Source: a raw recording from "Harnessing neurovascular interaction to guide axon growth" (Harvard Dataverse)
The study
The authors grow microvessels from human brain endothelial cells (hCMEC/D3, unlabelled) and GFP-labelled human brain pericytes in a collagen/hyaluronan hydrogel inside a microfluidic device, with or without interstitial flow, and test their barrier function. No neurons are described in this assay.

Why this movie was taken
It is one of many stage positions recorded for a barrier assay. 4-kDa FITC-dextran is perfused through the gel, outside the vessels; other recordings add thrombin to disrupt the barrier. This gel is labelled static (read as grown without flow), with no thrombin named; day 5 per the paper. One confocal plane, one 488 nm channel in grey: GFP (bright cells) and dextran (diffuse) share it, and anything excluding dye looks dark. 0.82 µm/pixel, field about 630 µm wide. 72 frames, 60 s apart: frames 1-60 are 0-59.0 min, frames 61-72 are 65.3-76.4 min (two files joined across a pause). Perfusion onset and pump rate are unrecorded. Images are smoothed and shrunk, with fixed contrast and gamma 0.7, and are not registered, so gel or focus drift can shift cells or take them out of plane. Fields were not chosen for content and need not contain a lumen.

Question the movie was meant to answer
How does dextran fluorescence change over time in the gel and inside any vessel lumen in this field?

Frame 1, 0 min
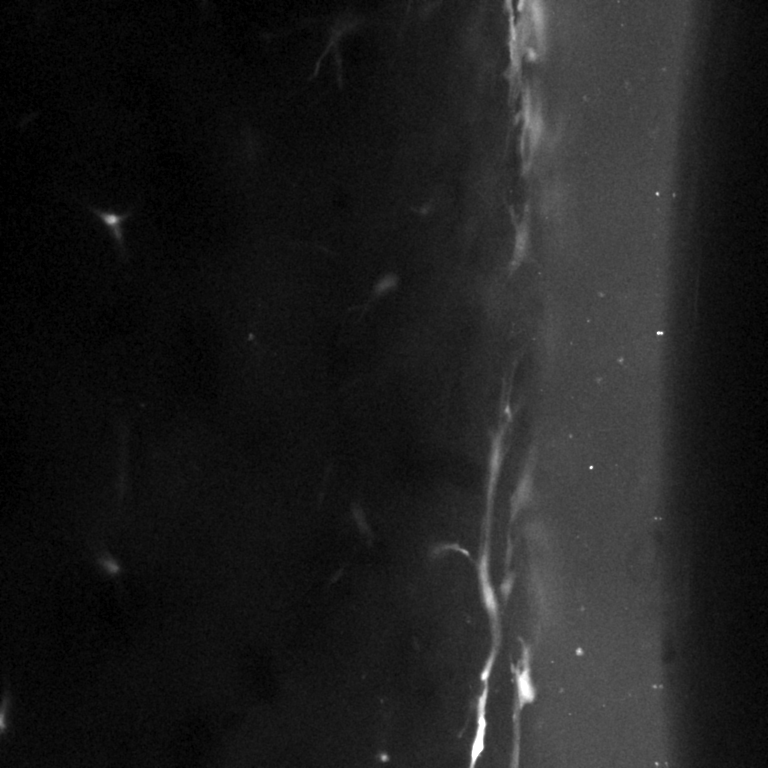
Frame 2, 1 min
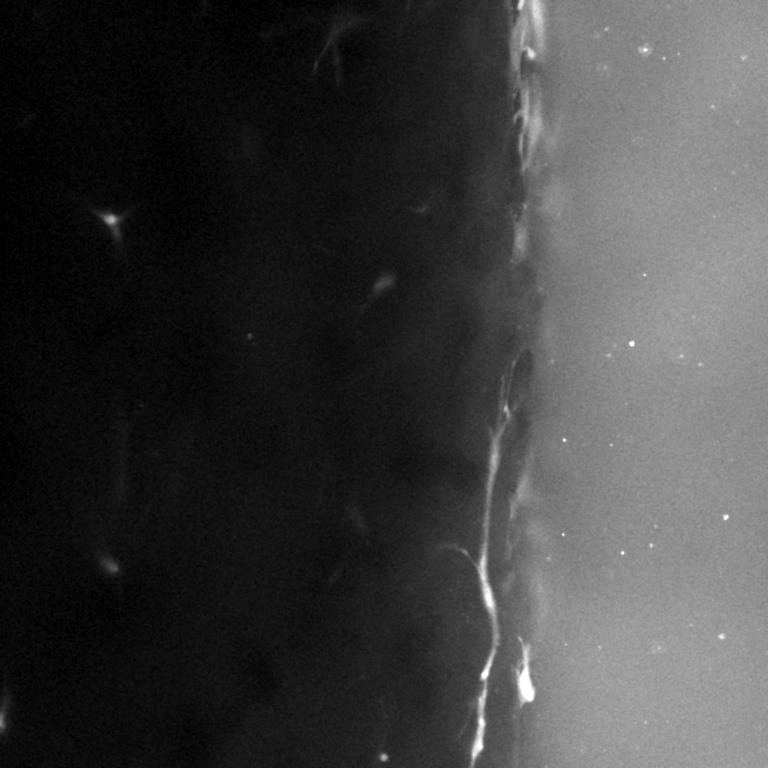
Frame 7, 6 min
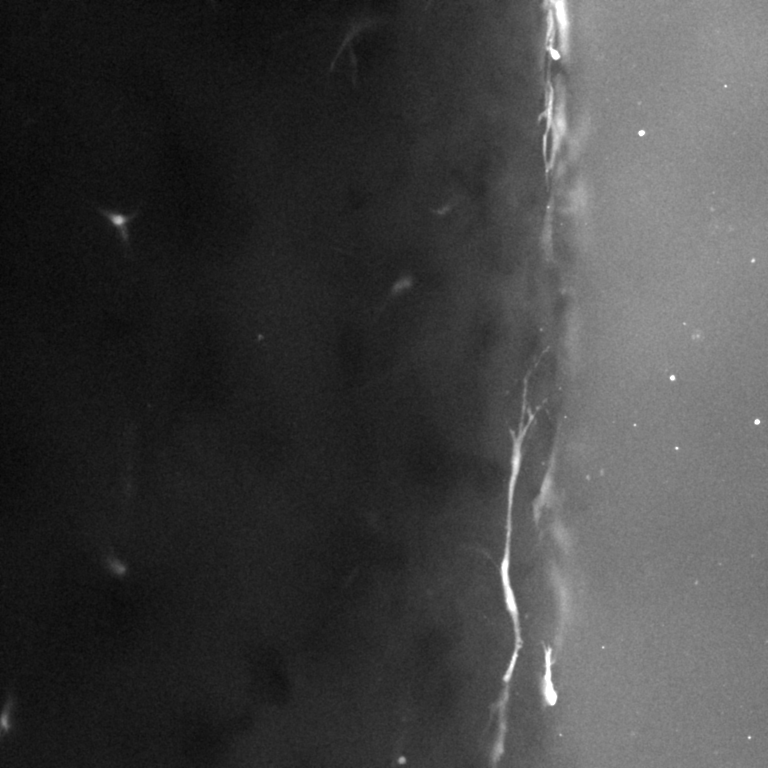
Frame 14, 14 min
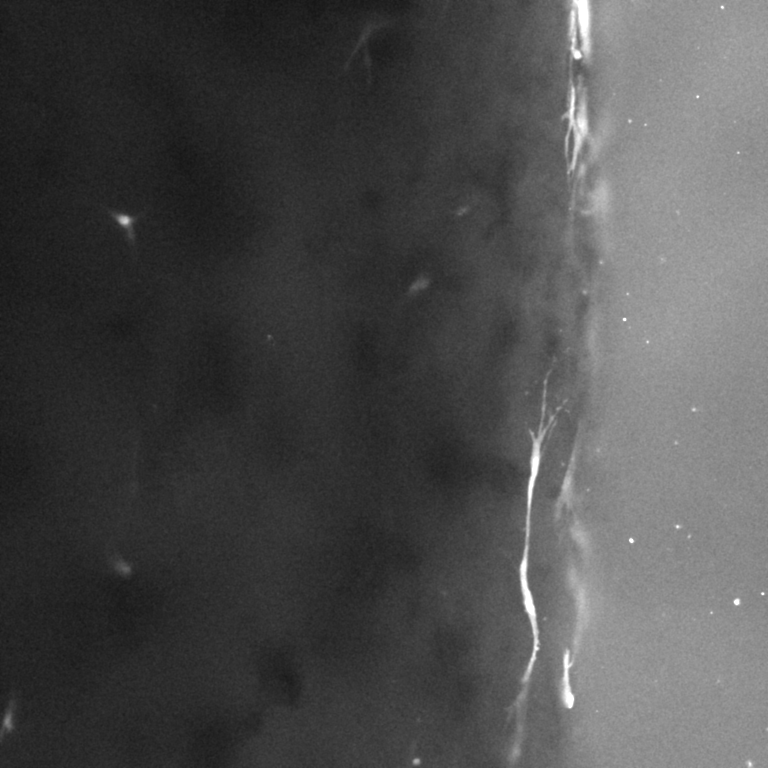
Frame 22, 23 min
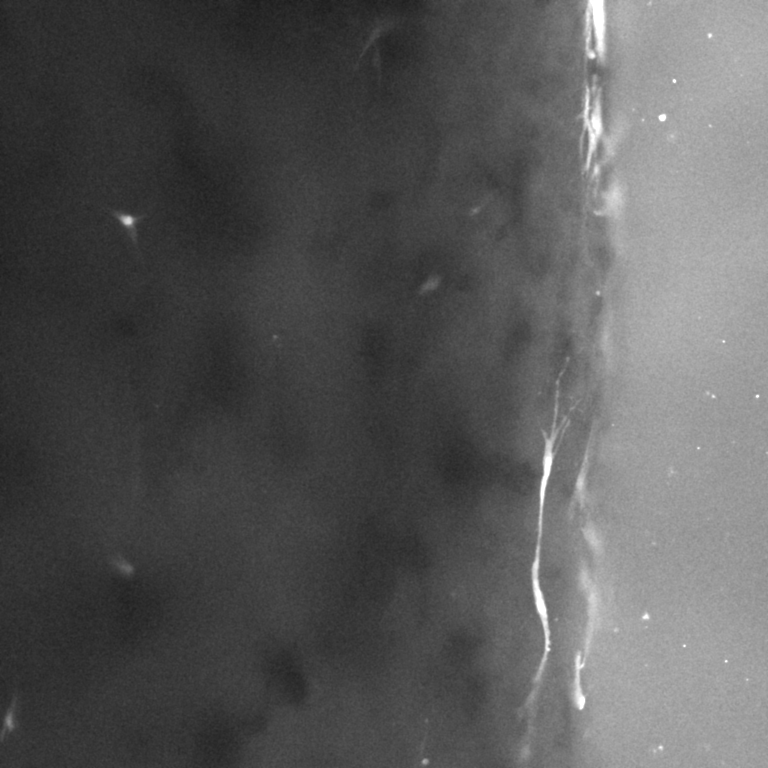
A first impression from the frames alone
The matrix stretches toward the fluid in a graded, slowly relaxing way, carrying its cells. Seen: edge pericytes are carried about 70-80 µm toward the fluid, mid-gel cells less, and the deep stellate pericyte about 20 µm. The rate falls from about 4 µm/min to a few tenths of a µm/min. The distance between deep and edge cells grows by about 17%, so this is strain and not stage drift alone. Inference: poroelastic swelling, or creep after a perfusion pressure change. A strain this large could load pericytes and any endothelial junctions during a barrier assay, in a device labelled static.

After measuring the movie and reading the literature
Gel edge stretches about 15% during dye test
As dye-laden fluid filled the channel beside a cell-filled gel, the gel edge crept about 70 micrometres into the channel over 75 minutes, stretching the gel by about 15% and carrying its cells along; the cause was not measured, but passive settling of a soft wet gel is the likeliest.

What is untested comes first: the cause. There is no pressure record, dye-free or cell-free control, z-stack or second edge field. The claim is limited to one movie.

In it, the edge of a cell-filled collagen/hyaluronan gel borders a fluid channel. Frame 1 shows a dim strip ending at a curved interface; a minute later the channel is full of dye. Over that interval the gel does not move. It then starts toward the channel and slows continuously for 75 min. All 80 of 80 accepted patches move toward the fluid, by about 21 um deep in the gel and 73 um at the edge. Seven landmarks agree: 21, 57 and 69 um for deep, middle and edge cells.

This is stretch rather than drift. The fit gives 15.9% normal to the edge and 2.7% along it; the tracker recovers a synthetic 16% stretch and gives zero for a rigid shift. A neighbouring position of the same device, filmed over the same minutes, drifts 2-4 um on average. The single deep-to-edge distance grows 14%, less than the 17% claimed. Edge and middle cells also fade from focus, so tilt may contribute, and strain in the deep half alone is poorly determined.

Passive re-expansion of a soft wet gel is the likeliest cause, about 65%. No single exponential fits, and onset follows channel filling, once. A first analysis suggested that deeper gel relaxed later, as fluid draining through a free face would predict. Resampling the patches did not confirm this: half-times were 11 min (9-14) near the edge and 5 min (1-13) deep. So poroelastic relaxation cannot be preferred over viscoelastic creep, swelling or far-side pressure.

None of five other movies shows stretch above 10%, and none contains a gel edge. One dilates 3-5%, one shrinks about 2% while shifting and rotating, one is null, one is near null and one uninformative. Decelerating motion of about 40 um in two of them later reverses, so mechanical settling is not confined to this device.

The paper perfuses devices at 2 uL/min in this assay, including those grown static; in the passages read it reports no deformation. Relaxation of collagen gels over minutes is established, and another chip study excludes the first 100 um partly for possible interface compression. This is a measured example of a known kind. Its practical lesson is that fixed regions near a gel edge can slide off their cells; effects on junctions or leak were not measured.

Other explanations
1. Stage drift: not the main cause (<3%). Rigid motion gives zero strain in the control, and the simultaneous neighbour field drifts only 2-4 um on average. Rigid jumps of about 2 um do exist.
2. Slanted edge or tilting gel crossing the single plane: contributes, since edge and mid cells defocus. The deep stellate cell tracks at >=0.98 and discrete cells move laterally by different amounts, but without z-stacks part of the 15% could be tilt. About 10% as main cause.
3. HA/osmotic swelling by the dextran solution: fits onset and direction; dev3 field06 in dye shows no strain but has no free edge in view. About 20%, within passive.
4. Far-side pump pressure with creep: fits direction; port geometry and rate for this file unknown. About 22%, within passive.
5. Recoil after compression by handling, a bubble or a meniscus: frame 1 shows a curved interface with particles on it; air and dye-free liquid cannot be told apart. About 23%, within passive.
6. Loss of cell contractile tension: would expand the gel; the sudden onset does not favour it, but no inhibitor or temperature test exists. About 10%.
7. Cell migration: cannot explain 80 of 80 patches and the gel boundary moving together. <2%. The remainder is unassigned.

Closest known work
Nearest opened: PMC4767858 (passages). Collagen gels modelled as nonlinear poroelastic in confined compression with relaxation over 300-2100 s. Same: drained collagen gel, slow relaxation. Differs: platen tests and models; no cells, HA or device.
PMC7617951 (passages): microfluidic collagen gel; discards the first 100 um partly for 'possible gel compression at the interfaces'. Same: recognises edge compression in a perfused chip. Differs: no time course found in the passages read.
PMC10539030 (passages): calls such gels poroelastic, with flow drag on cells and matrix. No matrix-strain passage found.
PMC7500532 (passages): cell-laden collagen microtissues relax and recover as stretched exponentials. Differs: imposed stretch, tension readout.
PMC5714996 and PMC6702460: abstracts only.
What is left as new: only the size and time course of the free-edge extension in one dye-perfusion barrier recording, starting as the channel fills.

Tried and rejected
Depth lag as evidence for poroelastic relaxation: withdrawn after patch resampling. Single-exponential and square-root-of-time laws: poor fits. Field18's 'longcell' patch gave +26 um, against the field average, and I read it as focus change with the patch sliding to other structure; this was judged by eye, so local motion there is not ruled out. Field14's affine fit: 11 tracks, intervals too wide. Dye entry as a flow-direction test: not pursued because GFP, haze, gamma and geometry confound it.

Could processing have made it? Smoothing, shrinking, fixed contrast and gamma do not move features in proportion to position, and the tracker controls pass. The join at 59-65 min adds at most a few um; most motion precedes it. A single unregistered plane could add apparent motion from tilt, which is the main processing-level risk. There is no projection or frame averaging in the description.

Ten searches matched titles and abstracts only; absence there is weak evidence.

